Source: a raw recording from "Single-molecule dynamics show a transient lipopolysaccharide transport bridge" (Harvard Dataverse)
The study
The authors image single dye-labelled subunits (LptA, B, C, D or E) of the machine that carries lipopolysaccharide (LPS) from the inner to the outer membrane of bacteria (inferred to be live Escherichia coli), using TIRF microscopy, which lights only the side of each cell next to the coverslip.

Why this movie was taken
It is one of several untreated controls for cells given an inhibitor of LPS synthesis (LpxC); the collection compares how long spots last and how they move. Grey is labelled LptB, the cytoplasmic ATPase of the inner-membrane complex (subunit inferred from strain numbers; dye unknown). No stimulus is recorded. Single panel: 150 frames, 0.50 s apart, 0 to 74.8 s, the start of a 200 s recording; a spot-rich 30.7 µm square cropped from an 82 µm field, 0.080 µm per pixel. Lightly smoothed, static background subtracted, fixed contrast (brightest objects saturate), no bleach or drift correction. Cell outlines are not shown. Spots are diffraction-limited and can vanish by bleaching, blinking or leaving the lit zone; some may be dye on the glass. Brightness and spot counts cannot be compared between movies.

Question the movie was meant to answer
Without the inhibitor, do LptB spots stay in place or move, and how long do they last?

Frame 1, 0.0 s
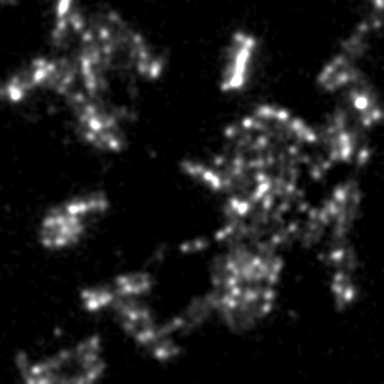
LptB is the motor of LPS export. In E. coli, two LptB copies sit on the cytoplasmic face of the inner membrane with LptF and LptG. Their ATP hydrolysis extracts newly made LPS and pushes it through LptC and onto a bridge of LptA across the periplasm, to LptD and LptE in the outer membrane (PMC8727689). This supply maintains the outer barrier as the cell grows. Mobility can therefore hint at assembly: an inner-membrane complex without a bridge should diffuse, whereas one joined to the outer membrane should be held nearly still, because outer-membrane proteins generally move little (OmpA does not diffuse beyond about 0.1 µm, PMC3637615). These untreated cells, with LPS synthesis uninhibited, provide the baseline for LptB movement and spot lifetime.

At the start, labelled LptB lies in many discrete spots over a fainter haze, within groups of cells packed into patches, the largest almost 20 µm long. The spots probably mark membrane-bound complexes near the glass; the haze could be fast-moving or out-of-focus LptB, or free dye. One isolated, cell-sized rod, about 4 µm long, is nearly saturated, so its molecules cannot be separated; it may carry more label or be a damaged cell that took up dye. One frame cannot show which spots are anchored.

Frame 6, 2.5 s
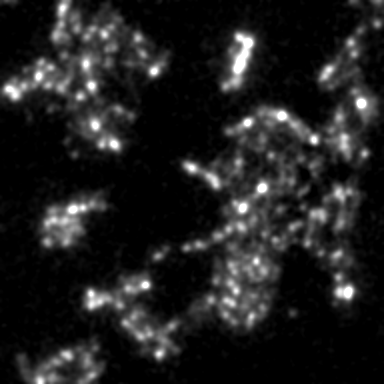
LptB already behaves as two populations: many molecules hold position while the signal around them reshuffles. Of about 200 spots resolved at the start, nearly half are still at their places after 2.5 s. In the large central patch, two bright spots about 2 µm apart stay put through all 2.5 s, as do the left-hand and middle spots on the patch's upper edge and several in neighbouring groups. The dimmer spots between them rearrange from one half-second exposure to the next, and a streak joining the central pair disappears, leaving two compact spots. In the upper-left patch, a spot arrives about 1 µm from a brighter fixed one between 1.5 and 2.5 s and then stays, as a newly captured complex would.

The shifting signal fits LptB complexes diffusing in the inner membrane, possibly mixed with free LptB; blinking or exchange with the lit zone could add to it. Many molecules are too crowded to follow individually. The stationary spots are candidates for complexes held by a bridge, but clusters or dye on the glass would also stay still, and 2.5 s sets only a minimum lifetime.

In the near-saturated rod, the brightest region shifts along the cell, so at least part of its label is probably mobile.

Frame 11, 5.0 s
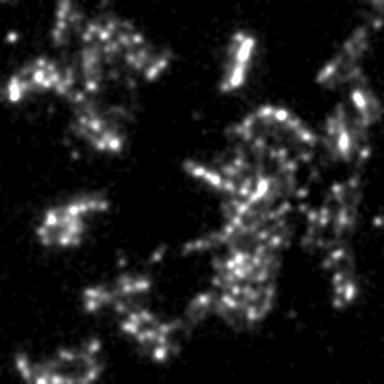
The candidate anchored LptB molecules mostly persist. Both spots of the central pair have now held their places for 5 s, the lower one dimming only slightly at the end. A beaded streak again links the two from 4.0 s and extends past the lower one. Because it comes and goes along the same line, part of it probably marks mobile LptB confined to one narrow membrane strip, perhaps a cell edge or the contact between neighbours. One bead between the pair stays at its own site from 4.0 s, however, so the strip also contains LptB that stops.

Along the patch's upper edge, the middle spot stays put, while the one to its left fades by 4.0 s and the right-hand spot shifts almost 1 µm along the edge by 3.5 s. If that is one molecule, it is diffusing within the membrane and is not held by a bridge; replacement by a neighbour would look similar. Fading could be release, bleaching or blinking.

Two isolated spots appear abruptly outside the patches by 5.0 s, probably dye or debris at the glass, so stillness alone cannot prove anchoring.

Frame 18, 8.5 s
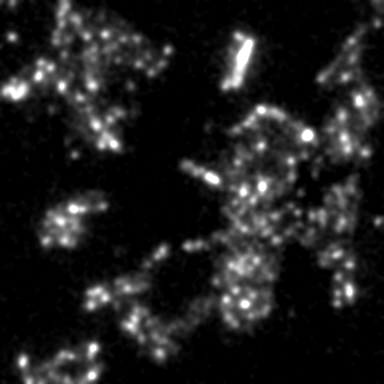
Individual LptB spots stay fixed for several seconds while the crowded background keeps mixing, as expected if some complexes are held and others diffuse. The upper central spot has remained in place through 8.5 s, and its lower partner holds to 8.0 s before fading. The streak between them dissolves, but a bead on it stays at one site throughout. That bead and the pair fit stopped complexes lying along a strip in which other LptB moves.

Along the patch's upper edge, the middle spot dims at 6.0 s and is lost into a smooth arc by 6.5 s; by 8.0 s a different focus stands out about 1.6 µm to its left. The right-hand spot stays put from 5.0 s and brightens sharply at 8.0 to 8.5 s. If it is the molecule that seemed to move earlier, it may have switched from diffusing to being held, perhaps by joining a bridge, but its identity is uncertain. Its brightening could be a second LptB arriving, dye recovery or movement toward the glass. Just below this edge, a spot appears by 7.0 s.

Two isolated spots outside the patches also persist, so stillness remains ambiguous.

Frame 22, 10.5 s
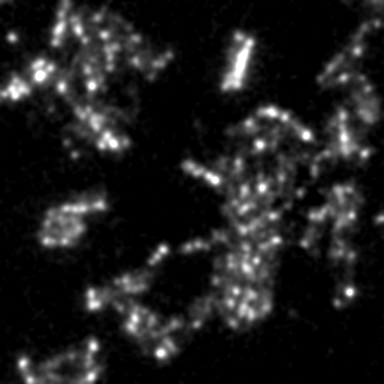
LptB keeps splitting between held and mobile molecules, and the upper central spot now reaches 10.5 s in place. Such persistence through constant reshuffling nearby fits a complex held by a bridge, with clusters or dye on the glass still possible.

The right-hand spot on the patch's upper edge stays bright through 9.0 s, drops abruptly by 9.5 s, then remains dimmer at the same site. That transient fits one extra labelled LptB joining and then leaving or bleaching while another stays; each complex carries two LptB copies, but passing neighbours could do the same. Just below the edge, the spot that appeared earlier brightens again by 9.5 s and holds through 10.5 s, perhaps a captured complex or a dye recovering from a blink.

Farther left along the edge, the focus that was brightest at 8.5 s becomes double and elongated at 9.5 to 10.0 s as signal spreads to the right, toward the site where the earlier middle spot sat. LptB diffusing along the membrane would do this.

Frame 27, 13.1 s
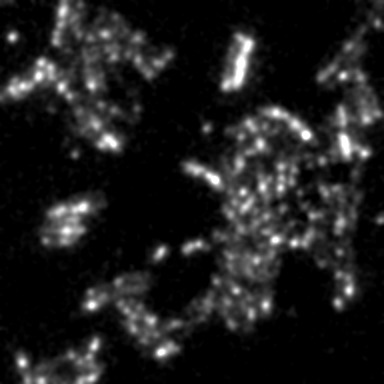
LptB still combines long-held molecules with a mobile pool. The upper central spot now reaches 13.1 s, but it broadens and brightens at 12.0 to 12.6 s, then is dimmer and elongated, so neighbouring LptB probably overlaps it. The spot below the patch's upper edge lasts too, dimming from 12.6 s. Lower in the patch, a spot that has been in place since the start brightens in one step at 10.5 to 11.0 s without moving. A second labelled LptB joining a held complex would do this; dye recovery or movement toward the glass remains possible. Right of the patch's middle, three beads in a row light up between 10 and 12 s and then stay at their sites, further candidates for held complexes.

The right-hand edge spot brightens again by 11.0 s, still in place. This weakens my idea of one extra LptB joining and then leaving; repeated overlap by passing molecules or blinking fits as well.

LptB along the upper edge now spreads into a nearly continuous arc, and in the neighbouring group it forms a bright bar by 12.0 s. Both suggest diffusion confined to narrow membrane strips, smeared within an exposure. A new spot outside the patches persists from 11.5 s, probably dye on the glass.

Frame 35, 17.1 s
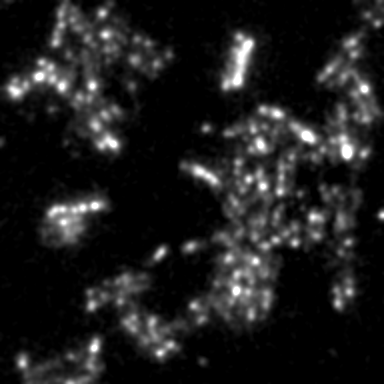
LptB in the lower lobe of the large patch stays at two sites occupied since the start, and both keep their places from 13.1 to 17.1 s. The lower one becomes brighter from 15.1 s without moving. The upper central spot reaches 17.1 s, compact again from 14.6 s. Such fixed positions fit bridge-held complexes, while the brightening could be another labelled LptB joining, dye recovery or movement toward the glass. Between the centre and the lobe, another long-held spot does the reverse: it drops in one step by 14.6 s to its earlier level and remains, as if the label that joined it near 11 s left or bleached.

Mobile LptB keeps redistributing nearby. A diagonal streak in the patch dissolves by 14.6 s, reappears along the same line at 15.6 s and is gone by 17.1 s. The bar in the neighbouring group disperses by 15.1 s, then a saturated spot appears there at 17.1 s. Diffusing molecules may have converged or one may have been captured, but a single frame cannot distinguish these.

One bright spot outside the patches vanishes between 14.6 and 15.1 s, probably by dye bleaching, blinking or detachment. Disappearance alone therefore cannot show that LptB has left a bridge.

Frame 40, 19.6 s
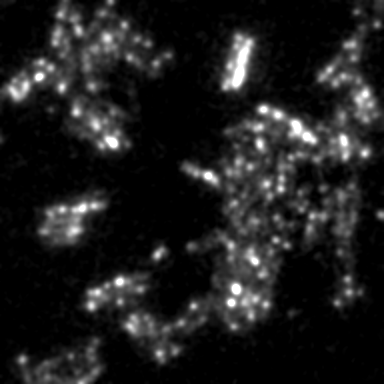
LptB keeps both populations, but some bright assemblies prove short-lived. The saturated spot in the group beside the large patch holds for only about 1 s; from 18.1 s its signal stretches, and by 19.6 s it peaks about 1 µm away. That favours a brief convergence of diffusing LptB over stable capture, though replacement by neighbours could look similar. Immediately beside it, a single compact spot keeps its site unchanged, as it has since the start.

Other LptB also keeps its place: the lower lobe's bright spot reaches 19.6 s and gains a resolved neighbour about 1 µm away, while the right-hand edge spot persists as signal builds beside it and separates into a second peak. The upper central spot, held for about 18 s, now gives way: it weakens at 18.1 s, flares at 18.6 s a fraction of a micrometre off its site, then fades there. Release fits, but overlap by a passing molecule followed by bleaching would look the same.

In a short, narrow strip at the patch's left, the brightest region shifts along its length, fitting LptB diffusing in confined membrane. An isolated spot outside the patch is lost by 19.1 s, again limiting what disappearance can say about bridges.

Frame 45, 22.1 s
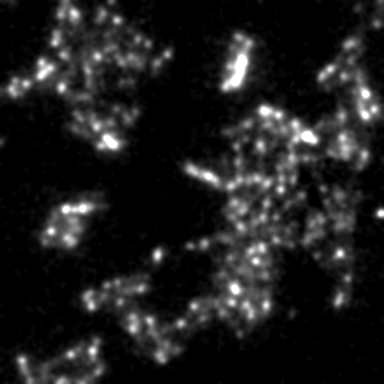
LptB shows both holding and dispersal again. In the lower lobe, the bright spot and a second one nearer the patch's centre keep their places through 22.1 s, as does a spot just below the upper edge, all fitting bridge-held complexes. The bright spot's lower neighbour dims slightly from 20.6 s but also stays. In mid-patch, two dim spots about 3 µm apart come up from 20.1 to 21.6 s and hold, perhaps newly captured complexes.

In the group right of the patch, LptB concentrates into a bright spot at 20.6 to 21.1 s, then gives way to diffuse signal by 22.1 s. This second brief concentration again favours converging mobile molecules over lasting capture.

Below that group, a faint spot brightens in place from 20.6 s and holds. It may be a newly captured complex, but an isolated spot outside the patches also brightens without moving, so dye recovery or a change in height above the glass fits too.

By 22.1 s a beaded row crosses the patch roughly in line with the narrow strip at its left, probably mobile LptB along a cell edge or contact.

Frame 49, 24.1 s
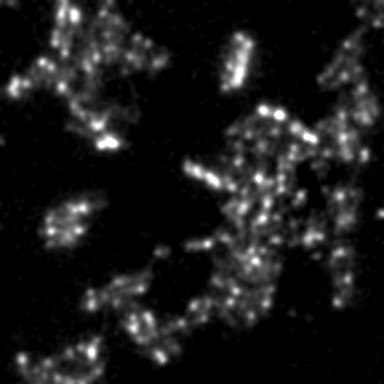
LptB loses some label from held sites over these 2 s, yet most of the sites themselves persist. In the lower lobe, the long-held bright spot weakens from 22.6 s but only returns to about the level it had before its rise at 15 s, still at the same place. Loss of one label from a complex or cluster that remains held fits this, by exchange or bleaching. Its companion nearer the patch's centre stays put. The spot below the upper edge holds through 23.6 s, about 16 s in all, then drops within a second, so its holding ended or its dye bleached. Below the right-hand group, the recently brightened spot lasts until 23.1 s, then stretches and weakens, closer to brief confinement than to lasting capture by a bridge.

Mobile LptB still reorganises quickly. The beaded row breaks up within half a second, and the right-hand group forms another bright spot for only 22.6 to 23.1 s. The right-hand edge spot, compact until 22.6 s, spreads into a short bar, so overlapping or moving molecules probably contribute there. Two spots farther left along that edge brighten in place.

Isolated spots outside the patches also fade, which keeps bleaching or blinking a strong alternative to release.

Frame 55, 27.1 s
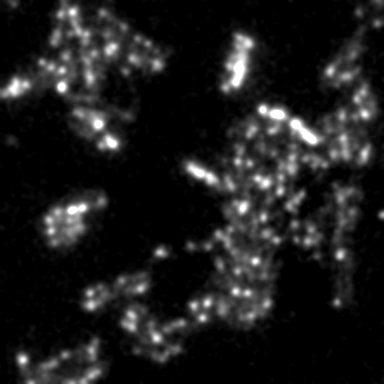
LptB holding continues at many sites while the remaining label keeps mixing. In the lower lobe, the spot nearest the patch's centre stays compact and fixed through 27.1 s, as expected of a bridge-held complex. Closer to the middle of the patch, a spot brightens at 24.6 s and keeps its place for the remaining 2.5 s. It is slightly elongated, so it may contain two unresolved complexes or LptB jittering within a small area; cluster or dye recovery would also fit. Two other mid-patch spots that came up near 20 to 21 s also remain.

Mobile LptB again follows narrow strips. Right of centre, a compact spot stretches into a streak about 1.5 µm long by 26.1 to 26.6 s, then turns uneven. The strip stays put while its signal redistributes, fitting diffusion along a cell edge. The concentration below it disperses by 25.6 s.

The right-hand edge bar stays nearly saturated and alternately fuses and separates, so its persistence cannot show that individual molecules are held there.

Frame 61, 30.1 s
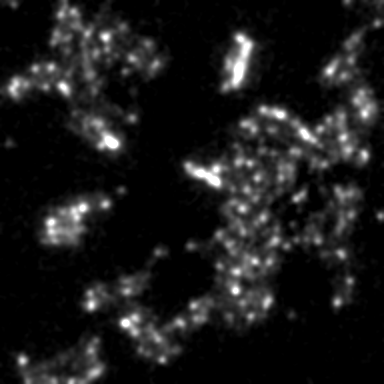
LptB continues to be held at several sites for seconds while the label around them mixes. In the large patch, the mid-patch spot that brightened at 24.6 s is still in place at 30.1 s. It becomes rounder and dimmer from 28.1 s, as if one of two overlapping molecules bleached or left. The lower-lobe spot nearest the centre also stays, and a third spot between these two holds its position throughout, brightening from 28.6 to 29.6 s. All three fit bridge-held complexes, with clusters still possible.

LptB along the upper edge loses its near-saturated signal. The bars shrink and thin, especially from 28.6 s, probably through bleaching or spreading along the membrane. In the narrow strip at the patch's left, signal shifts toward the patch, again fitting confined diffusion.

An isolated spot outside the patches drops sharply between 28.6 and 29.1 s. Such a loss without any evident membrane fits bleaching or detachment from glass, so holding times remain minimum estimates.

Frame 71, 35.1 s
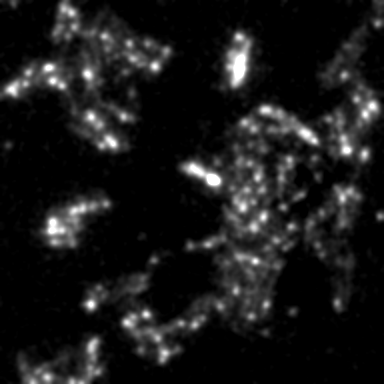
LptB still splits into held and diffusing molecules. In the large patch, two mid-patch spots about 2 µm apart and one farther down keep their sites from 30.1 to 35.1 s, fitting bridge-held complexes. The upper of the mid-patch pair brightens at 33.6 s and stretches at 34.1 s, so passing LptB probably overlaps it. The bright lower-lobe spot is steady through 32.6 s, then drops by 33.6 s to a lower level, still clearly in place. Bleaching of one of two LptB copies in a still-held complex fits, as does a cluster losing label.

LptB lights a beaded strip about 2.5 µm long at the patch's left margin, brightest toward the patch from 32.6 s and in line with a spot that had looked isolated. Parts of this strip have glowed at intervals since the start. That spot may therefore lie on a cell, so my reading of isolated spots as dye on the glass was too broad. In the short bright strip above, signal gathers at the end facing the patch from 32.6 s and stays, suggesting confinement or clustering there.

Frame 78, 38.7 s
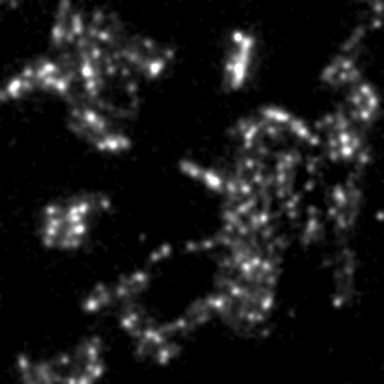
LptB flares at two mid-patch sites that were already occupied, then falls back. The pair, about 1.5 µm apart, has been in place since 29.6 s (upper) and 24.1 s (lower). The upper spot strengthens from 35.6 s, while the lower one is nearly saturated and elongated at 37.1 to 37.7 s, weakens sharply by 38.7 s and leaves only a thin streak. It had therefore held for about 14 s, long enough for a bridge-held complex or small cluster, before its label was released or bleached. The upper spot dims but stays at its site. Extra mobile complexes passing over both sites, or a change in membrane height above the glass, could explain the shared flare.

Less than 2 µm away, one spot keeps its place throughout, as does one in the lower lobe, so long-held LptB persists amid this turnover. Between them, another spot present since the start loses most of its signal between 37.7 and 38.7 s, after about 38 s in place. In the right-hand group, a compact spot also held since the start fades after 36.1 s.

The formerly isolated spot beyond the left-margin strip becomes a resolved pair lined up along a short segment, which strengthens the view that it lies on a cell. In the short bright strip above, the concentration facing the patch weakens and stretches, so that gathering was also probably not a fixed cluster.

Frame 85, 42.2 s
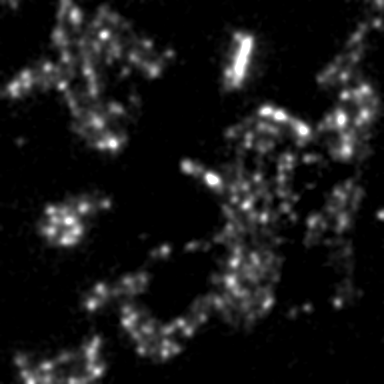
LptB leaves some long-held sites here while others remain. In the lower lobe, the bright spot, occupied since the start, vanishes within one exposure between 40.7 and 41.2 s, after about 41 s; signal flickers back at 42.2 s. At the lobe's edge, a spot in place since 1.0 s drops in one step between 41.7 and 42.2 s to about half its brightness, and stays. A step to half fits one of two labelled LptB copies bleaching or exchanging while the complex is still held. In mid-patch, two spots keep their sites with only small brightness changes, making them good candidates for bridge-held complexes. About 1.3 µm from one of them, the upper spot of the former pair flares at 39.7 s and then returns to its usual level in place. A neighbouring site brightens from 41.2 s, which needs no hop from it: another molecule was probably captured or recovered there.

LptB along the patch's upper edge condenses from smooth bars into three compact peaks by 42.2 s. The flanking peaks shift and merge beforehand, so much of this probably reflects confined diffusion. In the short strip at left, label thins in the middle and peaks at both ends from 41.2 s. The end facing the patch has stayed bright, so some LptB may be retained there despite the earlier weakening.

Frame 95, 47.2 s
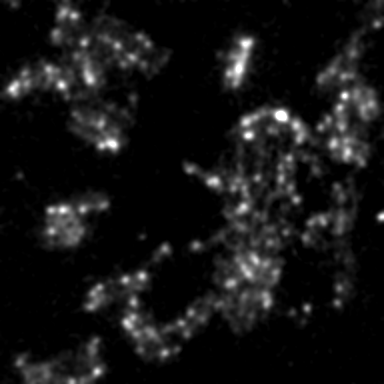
LptB keeps turning over around many fixed molecules. One mid-patch spot holds its site at every moment from 42.2 to 47.2 s, as a bridge-held complex should. A second, about 3 µm away and in place since 20 s, fades between 43.7 and 45.2 s, so its hold lasted about 24 s; release or bleaching would end it alike. A brighter spot below the first stretches at 43.2 s, is hardly visible at 44.7 s, then reappears nearly in place by 46.2 s, which fits blinking or replacement as well as release and recapture. In the right-hand group, spots first seen at 41 to 43 s also hold.

Below the right-hand group, a spot appears by 43.2 s, stays fixed through 46.2 s, then spreads into a short arc by 47.2 s. Temporary confinement followed by diffusion is probable.

LptB along the upper edge smears into an arc by 43.2 s, yet its middle peak stays put and grows brighter from 44.2 s while its neighbours disperse. Some LptB is therefore probably retained there, or clustered.

The near-saturated rod dims and resolves into separate peaks, probably through bleaching, so disappearances remain poor evidence of release.

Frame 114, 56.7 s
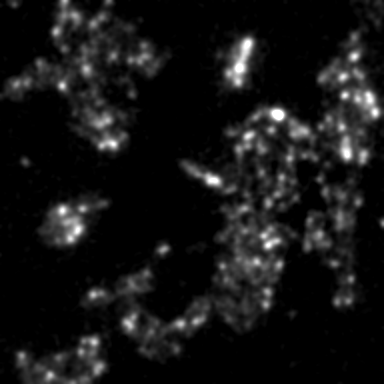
LptB holding on the large patch's upper edge is now the brightest in the movie, though not the longest. The middle spot, saturated since 40 s, is in place at every moment to 56.7 s while label on either side rearranges. This supports retention over passing diffusion, though such lasting brightness suggests several copies: clustered bridge-held complexes, an aggregate or dye on the glass. Dimmer sites hold longer and are better candidates for one or a few held complexes. One mid-patch spot disappears within an exposure at 48.7 to 49.2 s after about 28 s, another between 52.7 and 53.7 s after about 24 s, and the lower-lobe spot nearest the centre has been present since the start. A dimmer spot below the edge's left side also keeps its site despite fluctuating.

LptB forms a bright curved streak right of mid-patch at 48.7 s, breaks into beads by 50.2 s and partly refills the same line at 53.7 s. Two of the beads keep their sites before, during and after the streak, so it combines held LptB with molecules diffusing in a confined strip. On the edge's right arm, a bar gives way to shifting peaks and then spreads.

In the short strip at left, LptB stays concentrated at the end facing the patch, weaker at 50.2 s, strengthening the case for local retention.

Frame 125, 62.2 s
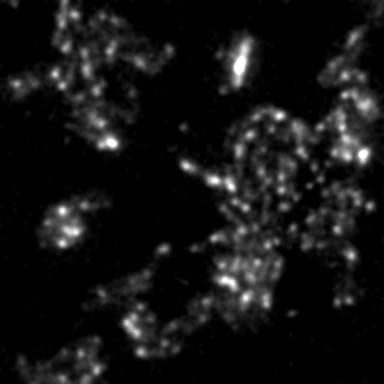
LptB retention on the large patch's upper edge weakens without the site moving. The middle spot fades unevenly from 58.7 s and is only moderately bright at 62.2 s, about 22 s after it saturated. Loss of some label from a multi-copy site fits, by bleaching or departure, whereas loss of a single molecule would have darkened it completely. In mid-patch, two spots about 1 µm apart blur into a bar at 59.2 s yet hold their sites from 57.7 to 62.2 s, as bridge-held complexes should.

In the right-hand group, LptB stays fixed at the lower end of a streak through 60.2 s. By 61.2 s that focus has dispersed, and a dimmer spot already present about 1.3 µm away brightens, saturating by 62.2 s. Diffusing LptB may have been recaptured there, but unrelated loss and gain look identical.

Beyond the short strip's patch-facing end, a new spot appears by 62.2 s, too recent to call captured. An isolated spot is lost by 58.7 s, so bleaching remains a rival to release.

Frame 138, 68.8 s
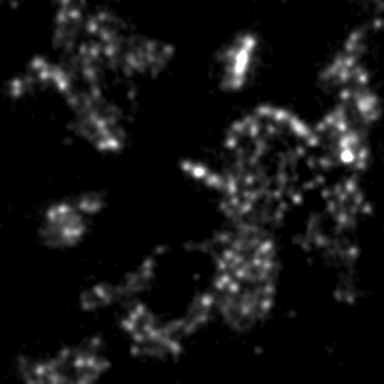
LptB recurs at the same membrane sites even after their signal fades, so dimming does not always mean permanent loss. The large patch's middle edge spot flares to saturation at 63.3 s, then dims but keeps its site through 68.8 s. Bleaching alone therefore cannot explain its earlier fading: blinking, exchange of labelled copies or movement relative to the glass must contribute.

In the right-hand group, the site saturated at 62.2 s weakens and stretches. A bright focus forms about 1.3 µm away by 66.8 s, near where the previous focus dispersed, at the lower end of the streak. Repeated capture at favoured sites would fit, but so would clusters or mobile LptB pooling in confined membrane.

Dimmer spots at the patch's left margin, below the short strip, and below the right-hand group stay fixed from 63.3 to 68.8 s, fitting bridge-held complexes. In the short strip, LptB forms a continuous bar at 66.8 s, then peaks between its former foci by 68.8 s, so retention at the patch-facing end is at most partial.

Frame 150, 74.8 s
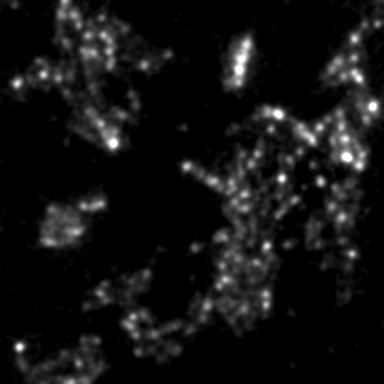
LptB ends this record as it began: many sites hold amid a mobile pool, as expected when some inner-membrane complexes are joined to a bridge. In the upper-left patch, a spot that arrived at about 2 s vanishes within one exposure between 72.3 and 72.8 s, after 70 s at one site with a nearly constant brightness. Bleaching or release would look the same, but the dye plainly can last that long. Its brighter neighbour, about 1 µm away, and the lower-lobe spot nearest the large patch's centre have stayed in place for the whole record.

In mid-patch, a compact spot keeps its site from 68.8 to 71.8 s, then gives way to a streak that shifts about 1 µm by 73.8 s. Release of a held complex into diffusion fits this better than bleaching, though a passing neighbour remains possible.

LptB in the right-hand group stays bright at its lower focus throughout, so my earlier alternative of brief pooling weakens; several retained copies or a cluster fit better. A dimmer spot higher in that group goes dark after about 30 s in place. The middle edge spot also recurs in place, while label on the right arm gathers by 71.8 s and disperses by 72.8 s. A new spot near the lower-left group appears by 70.8 s and stays fixed, possibly dye on the glass.

Untreated LptB thus stops for anything from a few seconds to more than 70 s, with bleaching, blinking and crowding preventing true bridge lifetimes from being read directly.

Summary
LptB is the inner-membrane ATPase that drives LPS toward the outer membrane. Complexes joined to an LptA bridge should be nearly still, while unjoined ones should diffuse. Throughout the 74.8 s, LptB shows both behaviours. About half of the resolved spots belong to stops of at least 3 s and about 30% to stops of at least 10 s, over a haze and streaks that redistribute between half-second exposures. Some stops are very long: the lower-lobe spot nearest the large patch's centre lasts the whole record, and a spot in the upper-left patch appears near 2 s and vanishes in one exposure after 72.3 s. The upper central spot keeps its site from 0 to about 17.6 s. Other LptB converges briefly and disperses, as in the right-hand group at 17.1 to 19.6 s, or redistributes along narrow strips (26.1 to 26.6 s, 48.7 to 53.7 s). The upper edge's middle site is saturated from 40 to 58 s, fades, flares at 63.3 s and is bright again at 74.8 s, so dimming there was not permanent loss. Total label falls by about a third, as expected of bleaching, without a clear shift from mobile to held LptB. Bridge attachment remains an inference, because no bridge or outer-membrane protein is labelled.

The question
The movie answers the question partly. Without inhibitor, LptB both stays and moves. Staying is best shown by the upper-left spot (2 to 72.3 s), a lower-lobe spot (0 to 40.7 s) and two mid-patch spots (20.6 to 48.7 s and 20 to 44 s). Movement is shown by rapid reshuffling from 0 to 2.5 s and by a spot that holds from 68.8 to 71.8 s, then becomes a shifting streak by 73.8 s. Visible stops range from a few seconds to more than 70 s; two other untreated fields gave a similar spread. These are not bridge lifetimes: bleaching, blinking and the record's end shorten them, while overlap, replacement or clusters can lengthen them. Inhibitor effects cannot be judged here.

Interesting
1. Some LptB stays at one site for tens of seconds. The upper-left patch's lower end is occupied throughout, and the upper edge's middle site repeatedly regains brightness. These could be long-lived bridges, favoured export sites, clusters or aggregates. A mesh such as peptidoglycan, suggested to confine the inner-membrane protein TonB (PMC5147803), could also hold LptB's partners. The long stops are fairly sure; their cause is not. Two-colour imaging with LptD and sparser labelling would test this.

2. LptB repeatedly fills the same narrow strips (26.1 to 26.6 s, 48.7 to 53.7 s), suggesting diffusion confined by cell edges or contacts. Beads in the second strip keep their sites while the streak comes and goes, so held and mobile LptB share it. I am moderately sure of the confinement, but TIRF geometry could create the strips. A membrane dye and tracking of sparse molecules would locate them.

3. Some fixed LptB spots change level without moving or vanishing. One rises at 10.5 to 11.0 s and returns to its old level by 14.6 s; another halves at 41.7 to 42.2 s. One of the complex's two LptB copies may join, exchange or bleach, but neighbours could overlap; confidence is moderate for the steps and low for the cause. Bleaching-step counts and two-colour LptB, compared with fixed cells, would help separate these.

